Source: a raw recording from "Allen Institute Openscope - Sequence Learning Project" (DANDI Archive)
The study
Head-fixed mice on a running wheel passively watch three 2 s greyscale natural movie clips (A, B, C) while four visual cortical areas are imaged at two depths each. Training sessions repeat A-B-C for 50 min, then show random order for 20 min. The study asks whether cortical neurons come to predict a learned sequence.

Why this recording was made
It is one of many, not chosen for what it shows. Awake female mouse 686385 (161 days; Cux2-CreERT2;Camk2a-tTA;Ai93) had one earlier training session on record. Two-photon imaging of primary visual cortex (V1), 175 µm deep, 49 min into the session. GCaMP6f in upper-layer excitatory neurons brightens when a cell fires. Left: fluorescence. Right: same field as dF/F against each pixel's clip median, 0% black to +72% white; steady brightness therefore looks dark, and flickering speckle is noise. 142 frames, 0 to 59.26 s, about 0.42 s apart, each averaging 4 raw frames; 1.17 µm per pixel. Motion-corrected, cropped, shrunk and smoothed; no bleaching correction. Clips change every 2 s; random order begins at 36.9 s with a second C in a row; grey screens start at 40.9, 48.9 and 50.9 s. Running speed is 0 to 1 cm/s throughout.

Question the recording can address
Which cells in this field change brightness, when, and is there any relation to clip identity, order or grey screen?

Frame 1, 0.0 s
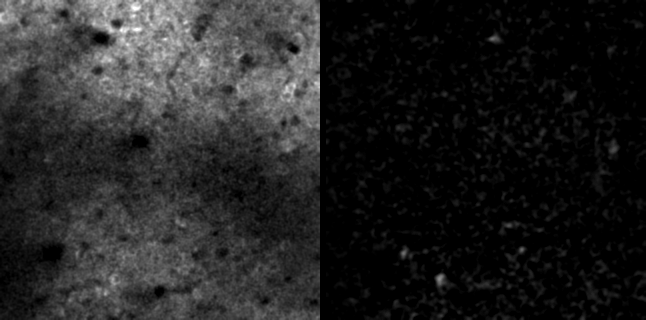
This is layer 2/3 of mouse V1, where excitatory neurons receive visual input by way of the thalamus and layer 4, along with feedback from higher areas, while local inhibition keeps their firing sparse. When one of them spikes, calcium enters through voltage-gated channels and binds GCaMP6f, which brightens within tens to hundreds of milliseconds and fades over several hundred more, so each 0.42 s frame blends neighbouring spikes. Dendrites and axons fill the space between somata with a diffuse glow, and a few somata show as rings because the sensor is largely excluded from nuclei. Blood vessels carry no sensor and leave dark holes; the broad dim band is probably the shadow of a vessel nearer the surface.

After 49 min of A-B-C, the coming switch to random order tests whether cells follow clip content, expected order or the loss of patterned input at grey screens.

At present the mouse is nearly still, and the network is sparsely active: only a handful of cell-sized spots sit modestly above their own medians, the clearest beside a vessel in the better-lit tissue away from the shadow. One frame cannot show whether they are rising or decaying, and steadily active cells would stay dark in dF/F.

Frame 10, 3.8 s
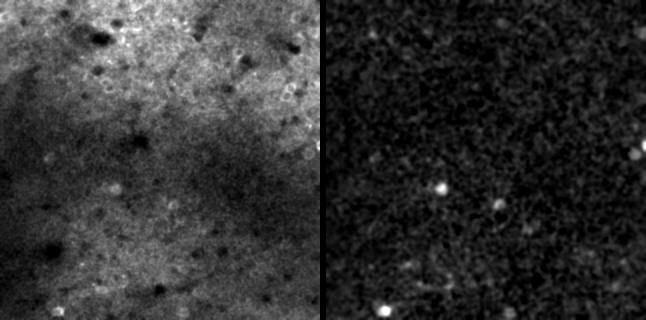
The network is passing activity among different small groups of neurons, as expected if each fires only when the movie puts its preferred feature in its receptive field. Counting back from 36.9 s, with A-B-C still in force, C ends near 0.8 s, A runs to 2.8 s, and B follows. At 0.4 s, about 1.6 s into C, an upper neuron and one at the lit margin both reach the top of the dF/F scale, then give way to three others at the change to A. During A, a cell in the shadow band climbs from faint at 0.8 s to its peak at 1.7 s and is mostly dim by 2.5 s, when a neuron higher up is the brightest. By 3.8 s, about 1 s into B, several others are active. The slow climb probably reflects repeated spikes summing on GCaMP6f.

Such turnover within a clip favours responses to particular movie moments, but spontaneous firing would look alike until A returns. The diffuse signal also rises at 3.8 s, to about 7% above its median. Vessels and quiet somata keep their pattern, so shared neuropil activity is likelier than brain movement.

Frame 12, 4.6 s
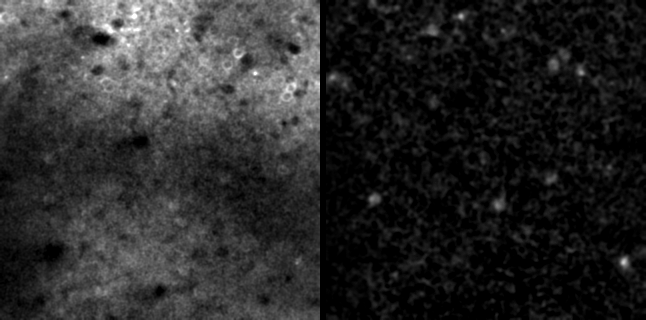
Late in clip B, activity passes to yet another set of neurons, each firing briefly. The cells brightest at 3.8 s, just below the shadow band and at the far lower edge, are nearly at baseline by 4.2 s, while a neuron beside an upper vessel flares as a sharp ring, its sensor-poor nucleus at the centre. A cell in the shadow band and one cut by the upper edge brighten with it, and by 4.6 s all three are fading as weaker spots appear in new places, including next to the ring cell.

Rise and near-complete fall within about one frame each suggests short bursts that stop, letting calcium pumps clear the cytosol and GCaMP6f release its calcium. One cell below the band instead dims at 4.2 s and partly recovers, probably from renewed firing, though the change is small. The diffuse rise of 3.8 s decays more slowly than these cells: more than a third of it remains at 4.6 s, as expected if many processes and out-of-focus cells contribute. B's return at 8.9 s will show whether this order repeats.

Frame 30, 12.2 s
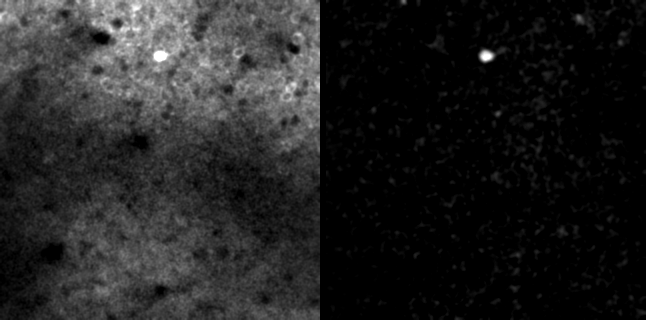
Individual neurons now track the movie. The upper neuron that fired late in C at 0.4 s fires again from 5.9 s, 1.1 s into the next C, with several others, including two neighbours and a ring-shaped cell at the shadow band's upper margin. Its signal has fallen well below the top of the scale by 7.1 s, yet it is strongly bright at 12.2 s, 1.3 s into the third C. Its 5.9 s companions are quiet then, so the ensemble does not return intact; they may respond less reliably.

The shadow-band cell returns in A and stays bright in every frame from 7.1 to 8.4 s, then decays through the first half of B, so it probably keeps firing through most of the clip.

The mid-B pattern returns too. A cell below the band is active at 9.7 s, and the lower-edge and upper-edge neurons of the previous B fire at 10.1 s, within about 0.3 s of their earlier moments. The diffuse signal rises with them, to about 4% above its median.

Three matching C's, two A's and two B's favour stimulus-locked firing over chance, but fixed order cannot separate clip content from learned expectation.

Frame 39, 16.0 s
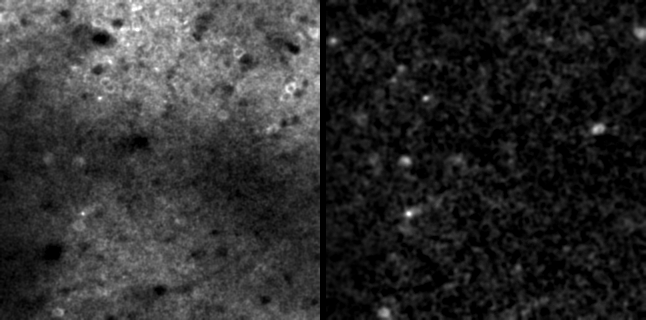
Firing passes from C's neuron to A's neurons, and the shadow-band response to A has now recurred in three successive showings. The cell that marks C is decaying at 12.6 s, still within C, and is gone by 13.4 s. A ring cell below the band and a corner neuron fire at 13.0 s, just after A begins. The shadow-band neuron then brightens at 13.4 s, dips at 14.3 s, recovers by 14.7 s and stays high until 15.6 s, well into B. The dip points to two bouts of firing. Neither earlier A showed such a dip, so the second bout is more likely extra, variable firing than a fixed second feature of A.

Two neurons beside upper vessels brighten from 13.9 s and peak together at 14.3 s. One mostly clears by 14.7 s, while the other stays strong then and fades by 15.1 s, probably after a larger burst or extra spikes.

At 16.0 s, about 1.1 s into B, faint rings and pinpoint spots appear amid a diffuse rise of about 5%. This is the third such rise at that moment in B, with fixed structures unchanged, so shared visual drive is now the better explanation than a focus shift.

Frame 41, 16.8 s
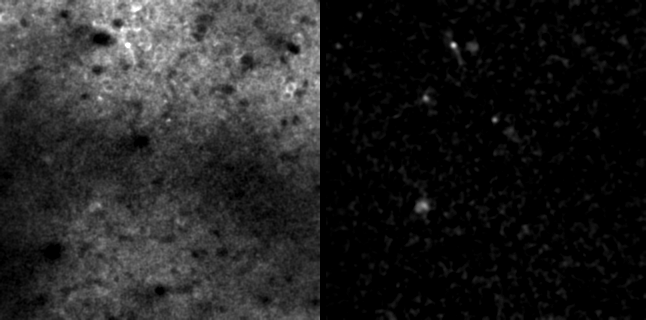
A neuron among the upper vessels fires the strongest burst of this interval late in B: it is unremarkable at 16.0 s, reaches the top of the dF/F scale at 16.4 s, and keeps about a third of that signal at 16.8 s. That is an ordinary loss for GCaMP6f across one frame here, so a burst that stops is enough to explain it. The neuron cut by the upper edge fires at 16.4 s as well, as it did in both earlier B's. A neuron near the lit tissue's far edge strengthens at 16.4 s and then disappears, while one at the shadow's upper margin appears and mostly fades.

By 16.8 s the diffuse signal has fallen below its median, again near B's end, and a bright point with a thin process, probably a dendrite, appears near the burst cell. The general pattern of vessels and quiet somata stays the same through this drop, so a sizeable focus shift is unlikely and the fall probably reflects fading shared activity. The cell below the band was already active at 15.6 s and is brightening again.

The upper neuron that flared late in B at 4.2 s is a different cell, further along by another vessel.

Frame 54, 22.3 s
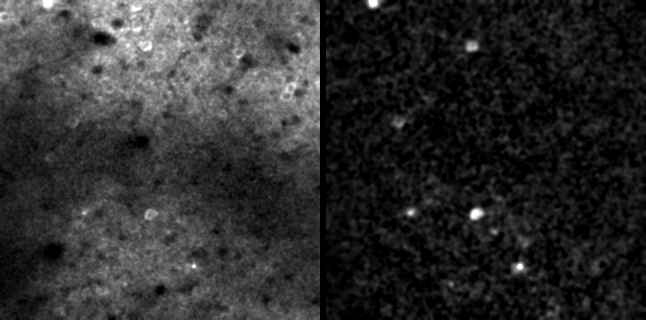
Neurons preferring A, B and C now recur at matching clip moments. The shadow-band cell is strongly bright at 19.3 s (0.4 s into A), stays so to 20.2 s, is weak at 20.6 s and nearly gone at 21.4 s, in B. It has now fired in four A's out of four. In C, the upper neuron near the top of the scale at 18.5 s, 1.6 s into the clip, is the same one that marked the three previous C's; it is nearly cleared by 19.3 s. The neuron among the upper vessels that burst at 16.4 s is bright again at 22.3 s, as a ring, about 1.4 s into B each time, and the upper-edge neuron fires in its fourth successive B.

The cell below the band brightens further from 16.8 to 17.7 s, so it probably fired again.

At 22.3 s several neurons light up together, with pinpoint processes and a diffuse rise of about 5%, again past midway through B. Four rises in four B's make chance unlikely, and the unchanged pattern of vessels and quiet somata favours shared visual drive over a focus shift. Fixed order still leaves content and learned expectation confounded.

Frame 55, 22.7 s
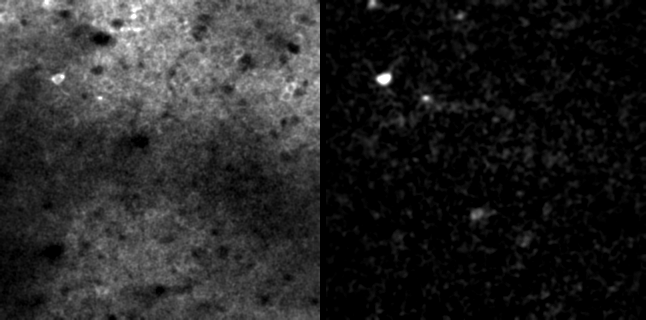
Late in B, about 1.8 s into the clip, the group active at 22.3 s falls away and a different neuron takes over. The ring cell below the shadow band drops from the top of the scale to about a third of its signal, as GCaMP6f would after a burst. The upper B neuron is nearly at baseline, repeating its rapid loss at the same stage of the previous B. Meanwhile, a neuron near the shadow's upper margin reaches the top of the scale, its angular soma sprouting faint processes, as expected of a pyramidal cell with basal dendrites. A nearby bright point is probably a dendrite crossing the plane; the same point was active late in the previous B.

The diffuse signal falls back to its median as these cells go, as it did near the end of earlier B's, so the shared activity seems to end before the clip does. Vessels and quiet somata keep their pattern across the drop, so a sizeable change of plane is unlikely, although a very small one cannot be excluded. The new cell's strong signal suggests firing; its return in a later B would test this.

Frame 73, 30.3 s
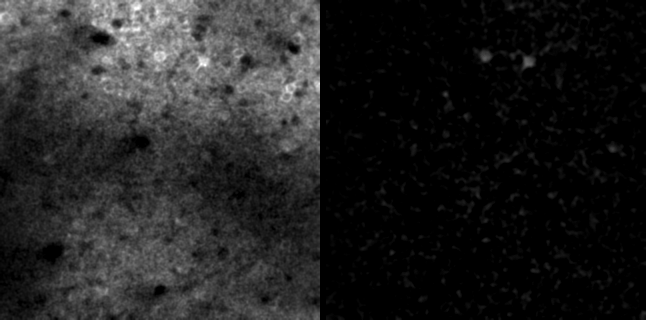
Layer 2/3 keeps to its clip-locked sequence, with strength that varies from cycle to cycle. In C, a ring-shaped neuron fires at 24.0 s, then the upper C neuron reaches the top of the scale at 24.4 s, 1.5 s into the clip, with a weaker response at the lit margin. The C neuron fires again in the next C but only weakly, at 30.3 s, beside an angular neuron with short processes; the ring cell of 24.0 s is at baseline.

In A, the shadow-band neuron fires at 25.6 s, 0.7 s into the clip, and is nearly gone by 26.5 s. It has answered five A's in a row, though this response is briefer and smaller than before. A ring cell beside a vessel fires late in A.

In B, a cell below the band, faintly bright at 22.7 s, is brighter at 27.7 s, and the upper-edge neuron fires at 28.2 s as in every B so far. The same bright point, probably a dendrite, is active from 27.7 to 28.6 s. The diffuse rise is early and weak, about 2%. The strong late-B cell of 22.7 s does not fire again, so it is an unreliable participant. Stable timing with variable gain matches V1 responses to repeated natural movies in other mice [PMC8397750].

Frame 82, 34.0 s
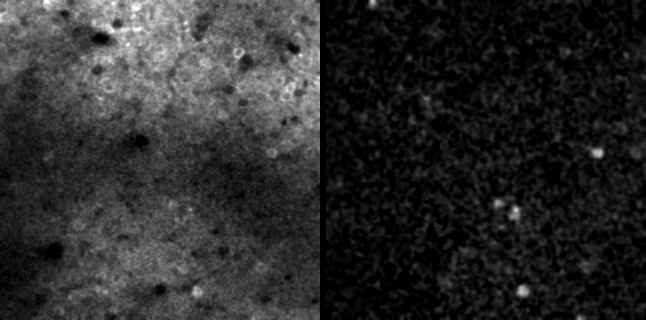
A neuron in the shadow band fires a strong burst early in A, its sixth response in six A's. It is silent at 31.1 s, at the top of the dF/F scale by 31.5 s (0.6 s into A), still bright at 31.9 s and close to baseline by 32.8 s, as expected of a burst followed by GCaMP6f decay. The response begins within the same 0.3 to 0.7 s window as in the three A's before, but it is shorter than in the early cycles, when the cell stayed bright for most of the clip. Fewer spikes per visit, with unchanged timing, would produce this.

The two upper neurons active in C are quiet by 31.1 s, and late A is nearly silent. In B, several neurons light up together at 34.0 s: a neighbouring pair and a lower ring cell below the band, another at the lit tissue's margin, and the upper-edge neuron that has fired in every B. Both cells of the pair had been active in earlier B's. The diffuse rise returns with them, again midway through B, while fixed structures keep their pattern. Compact somata and repeated timing favour firing from shared visual drive.

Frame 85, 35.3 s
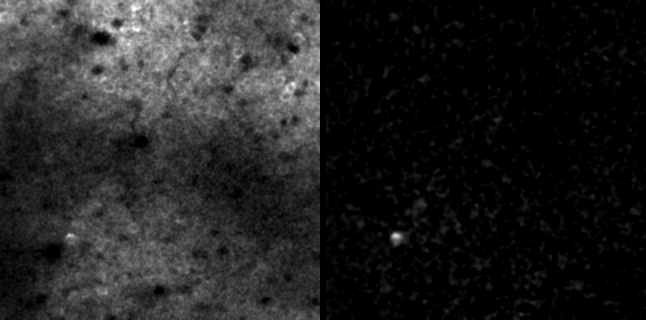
The late-B ensemble widens and then collapses as the movie changes to C. At 34.5 s, 1.6 s into B, the lit-margin cell, one of the neighbouring pair and the lower ring cell are still active. They are joined by a ring cell near the field's edge, an angular neuron with short processes below the band, an upper corner cell and a few others, the widest recruitment of any B so far. This staggered recruitment suggests neurons tuned to successive movie moments, amid shared excitation.

By 34.9 s, at the B-to-C change, only the angular and edge ring cells remain clearly above baseline among the somata, both weaker. Spiking has probably stopped, and the loss is no faster than isolated bursts elsewhere in this recording, where about a third of the signal is left after one frame. The diffuse signal falls with them, as near the end of earlier B's, while vessels and quiet somata keep their pattern. The fall is therefore better read as the clip's drive ending than as a focus shift.

At 35.3 s, 0.4 s into C, one neuron beside a lower vessel brightens almost alone, which favours local firing.

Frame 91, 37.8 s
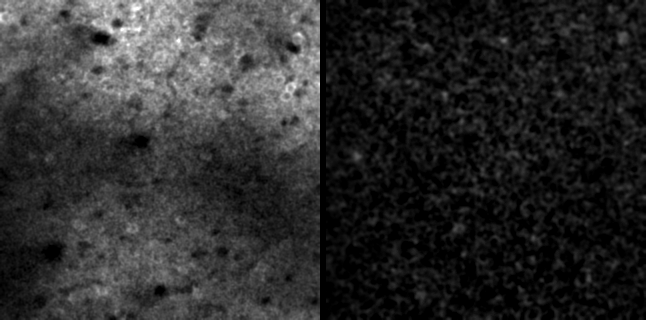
The first surprise in order brings no broad surge of firing. In the first C, the lower-vessel cell is still active at 35.7 s, joined by a cell beside an upper vessel at the top of the scale and a far-corner ring cell. All three are quiet by 36.1 s, as the upper C neuron climbs, peaks at 36.6 s and decays to a ring at 37.0 s. It has now fired late in every C, so it remains tied to that clip.

A neuron with a faint process fires at 37.0 s, too close to the switch to call a violation response. At 37.4 s, 0.5 s into the second C, a ring cell below the band fires strongly, leaving only weak afterglow by 37.8 s. It had fired strongly once before, at 13.0 s, at the start of A, and A is the clip the trained order would have placed here. That makes it a candidate for expectation, but a single event could equally be variable firing.

At matching moments the lower-vessel, upper-vessel and corner cells stay silent. They were also silent then in every earlier C, so this is their usual behaviour and says little about repetition or order.

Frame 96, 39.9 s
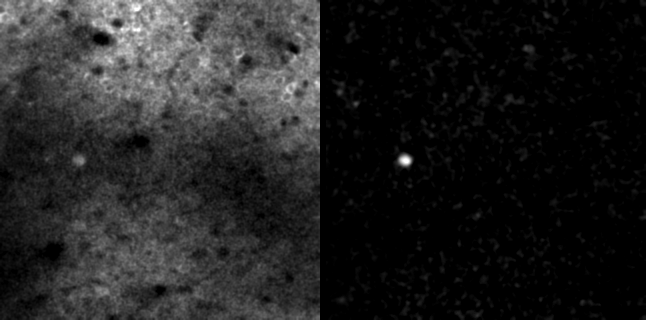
Two clip-specific neurons respond to what is shown, although the order has changed. Late in the second C, the upper C neuron bursts at 38.2 s, 1.3 s into the clip, its usual moment, and decays to a weak soma by 39.1 s. Trained order would have put A here, and the shadow-band A neuron stays dark throughout the clip. A lit-margin cell, which had fired beside the C neuron at 0.4 and 24.4 s, fires with it and clears faster.

A, recorded as starting at 38.9 s, then brings the shadow-band neuron back: silent at 39.1 s, near the top of the dF/F scale by 39.5 s and still bright at 39.9 s, 0.6 and 1.0 s into the clip, matching 31.5 and 31.9 s. This favours clip content over expected position, although C still came before A.

A corner neuron is active from 38.7 to 39.1 s, spanning the C-to-A change. The ring cell below the band fires at 39.1 s, at A's start as at 13.0 s, then a scattered group at 39.5 s, nearly gone by 39.9 s. Short bursts followed by GCaMP6f decay would explain that loss.

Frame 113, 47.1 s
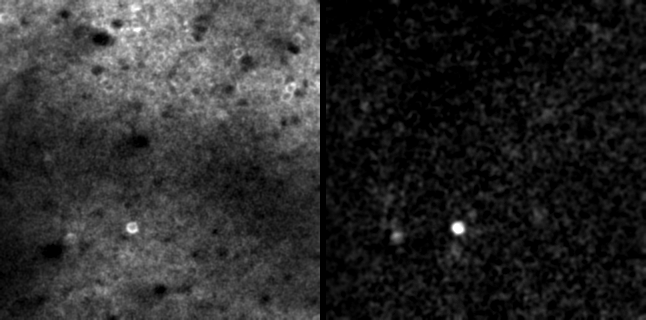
Loss of patterned input does not silence this patch; firing increases during the grey screen. The patch is already nearly quiet late in A, at 40.3 to 40.8 s, so the silence at 41.2 s, 0.3 s into grey, continues a lull that began before the screen changed. The lit-margin and top-edge neurons then brighten by 41.6 s, and an upper ring cell joins at 42.4 s. Grey replaces the expected B, but none of the three has fired clearly in B, so recall of B is not supported. A response to the screen and spontaneous firing remain possible. The diffuse signal rises with them, so it needs no movie.

C follows at 42.9 s. The margin neuron fades, then brightens again at 44.1 s together with the upper C neuron, 1.2 s into the clip, so C drives both.

A follows at 44.9 s. The ring cell below the band fires at once, at 45.0 s, and the shadow-band neuron peaks at 45.8 s, 0.9 s into A. By 47.1 s, 0.2 s into a second A in a row, the ring cell fires strongly again. It now marks A's start in three successive A's.

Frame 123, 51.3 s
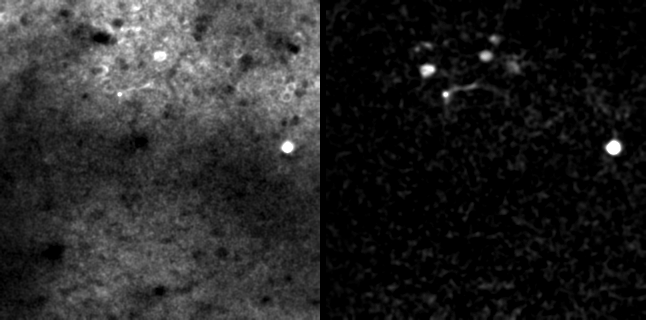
A second A in a row barely recruits the shadow-band neuron. At 47.5 s, 0.6 s into the clip, its dF/F rises only about 15%, against roughly 80% or more in all eight earlier A's. The ring cell below the band had just fired normally at this A's start, and the vessel-side ring cell fires late in it, at 48.3 s, as in several earlier A's. The loss is therefore specific to some neurons. Adaptation to the repeat, the lost C-to-A context, or ordinary variability could cause it.

The grey screen is again followed by vigorous firing. The patch is already silent at 48.8 s, before grey, and only one small cell stands out at 49.2 s. The top-edge neuron fires by 49.6 s, 0.7 s after grey begins, the same delay as in the first grey. The lit-margin neuron fires from 50.4 s and reaches the top of the scale by 51.3 s, so both repeat their grey activity. The upper C neuron fires at 50.9 s without any movie.

The bright point with a long thin process at 51.3 s is probably an active dendrite, since fixed structures keep their pattern as it appears. Spontaneous recurrent activity, rebound from inhibition, or feedback could drive the grey firing.

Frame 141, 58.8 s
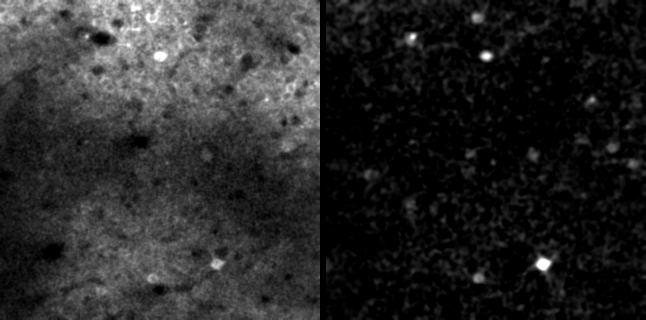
When the movie restarts, the patch follows the clips shown, in their new order. Late in grey, at 52.5 s, the margin neuron has decayed, the dendrite-like process is gone, and neurons near the upper vessels and corner fire instead, so grey-screen activity also moves between cells.

C begins at 52.9 s. Few cells stand out at 53.8 s, but the upper C neuron and the margin neuron respond at 54.2 s, 1.3 s into the clip. A corner neuron is active from 54.6 s and peaks at 55.1 s, as the clip changes. It had done this when A followed C; now B follows, so it tracks C's end and not A's beginning.

In B, the upper-edge neuron fires at 56.3 s, 1.4 s into the clip, amid a diffuse rise and several other B cells. B here follows C, out of the trained order, so content is enough to bring these responses back.

C returns at 56.9 s. The upper C and margin neurons fire at 58.4 s, and at 58.8 s an angular neuron below the band fires strongly, as it had late in C at 6.7 s. The shadow-band A neuron stays dark throughout, as expected with no A shown.

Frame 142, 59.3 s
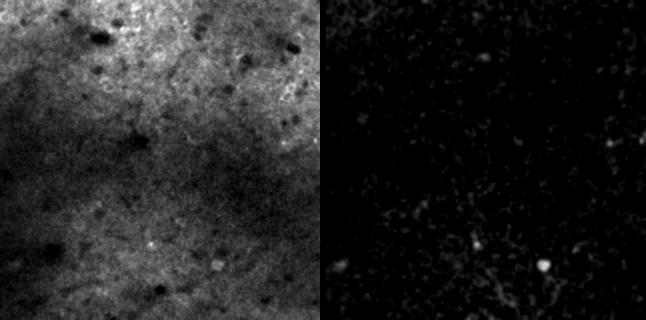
The ensemble active late in C collapses as the movie moves on to B. By 59.3 s, 0.4 s into B, the angular neuron below the band is dimmer but still the brightest cell, plausible GCaMP6f decay after a strong burst. The upper C neuron keeps only a faint trace, and its weaker companions are gone.

Here vessels and quiet somata do change more than between most frames. The angular soma turns rounder without its short processes, and new bright points with thin processes, probably dendrites, appear, so a slight shift of the plane probably adds to the loss.

Overall, single neurons follow clip content. The shadow-band cell fired in eight of nine A's, the upper C cell in every C and the upper-edge cell in every B seen to its middle, in trained and random order alike. Strength varied more than timing, and the one A that failed was a repeat. Both grey screens brought firing in the margin and top-edge cells. No broad order-violation response stands out, though so few trials cannot exclude one.

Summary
Layer 2/3 excitatory neurons of V1 pool thalamic input relayed by layer 4 with local and feedback input, while inhibition keeps their firing sparse. Spikes admit calcium, which brightens GCaMP6f, and the signal fades once firing stops. In this nearly still mouse, activity passed between small groups of neurons at moments fixed by the clip. A shadow-band neuron fired in eight of nine A's, starting 0 to 0.7 s in, and stayed dark in C and grey. An upper neuron fired 1.1 to 1.7 s into every C, and an upper-edge neuron about 1.1 to 1.6 s into all seven B's seen to their middle. All three kept their clip and timing after the order became random. A wider group and the diffuse signal rose midway through B and fell before its end. Response strength varied, as in other V1 recordings with repeated movies [PMC8397750]. The repeated C at 36.9 s produced no surge. Both grey screens followed a lull late in A, and firing then rose (41.6 to 42.9 s, 49.6 to 52.5 s).

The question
Largely yes for clip identity. The A, B and C neurons follow what is shown: the C cell fires in the unexpected second C (38.2 s) while the A cell, due by trained order, stays dark, and the B cell fires at 56.3 s when B follows C. That favours content over expectation. Order could still adjust strength. In the second A in a row (47.5 s) the shadow-band cell reached about 15% dF/F, against roughly 80% or more in the other A's, while another A cell fired fully; adaptation, context or variability could explain this. For grey, a lit-margin and a top-edge neuron fired in both periods, but neither is exclusive to grey, since the margin cell also fires in C. Prediction is neither shown nor excluded, with few repeats and few violations. In mice trained on grating sequences, layer 2/3 of V1 gave no significant response to substitutions but did to omissions [PMC10849505].

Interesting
First, diffuse signal rose midway through every B, usually by 4 to 7% above its median but only about 2% at 27.7 and 56.3 s, and fell near its end, including the B out of order. The same timing appears in this mouse's recordings three days earlier and later, so chance is unlikely. Vessels and quiet somata kept their pattern at these moments, which argues against a sizeable focus shift. I favour shared visual drive of the neuropil, with fairly high confidence; pupil and face video would test movement locked to the movie.

Second, the margin and top-edge neurons fired in both grey periods, the top-edge cell 0.7 s after each first grey began. A response to the screen, release from inhibition or spontaneous recurrent activity could cause this. Recall of the expected B is unlikely, since neither cell fired clearly in B. Confidence is moderate for a grey-related response; many grey trials after different clips would help.

Third, a ring cell below the band fired at the start of four A's (13.0, 39.1, 45.0, 47.1 s), and otherwise strongly only at 37.4 s, when A was due but C was shown. That could be an expectation signal, but it is one event, from a cell that missed most trained A's. Confidence is low; many order switches would test it.

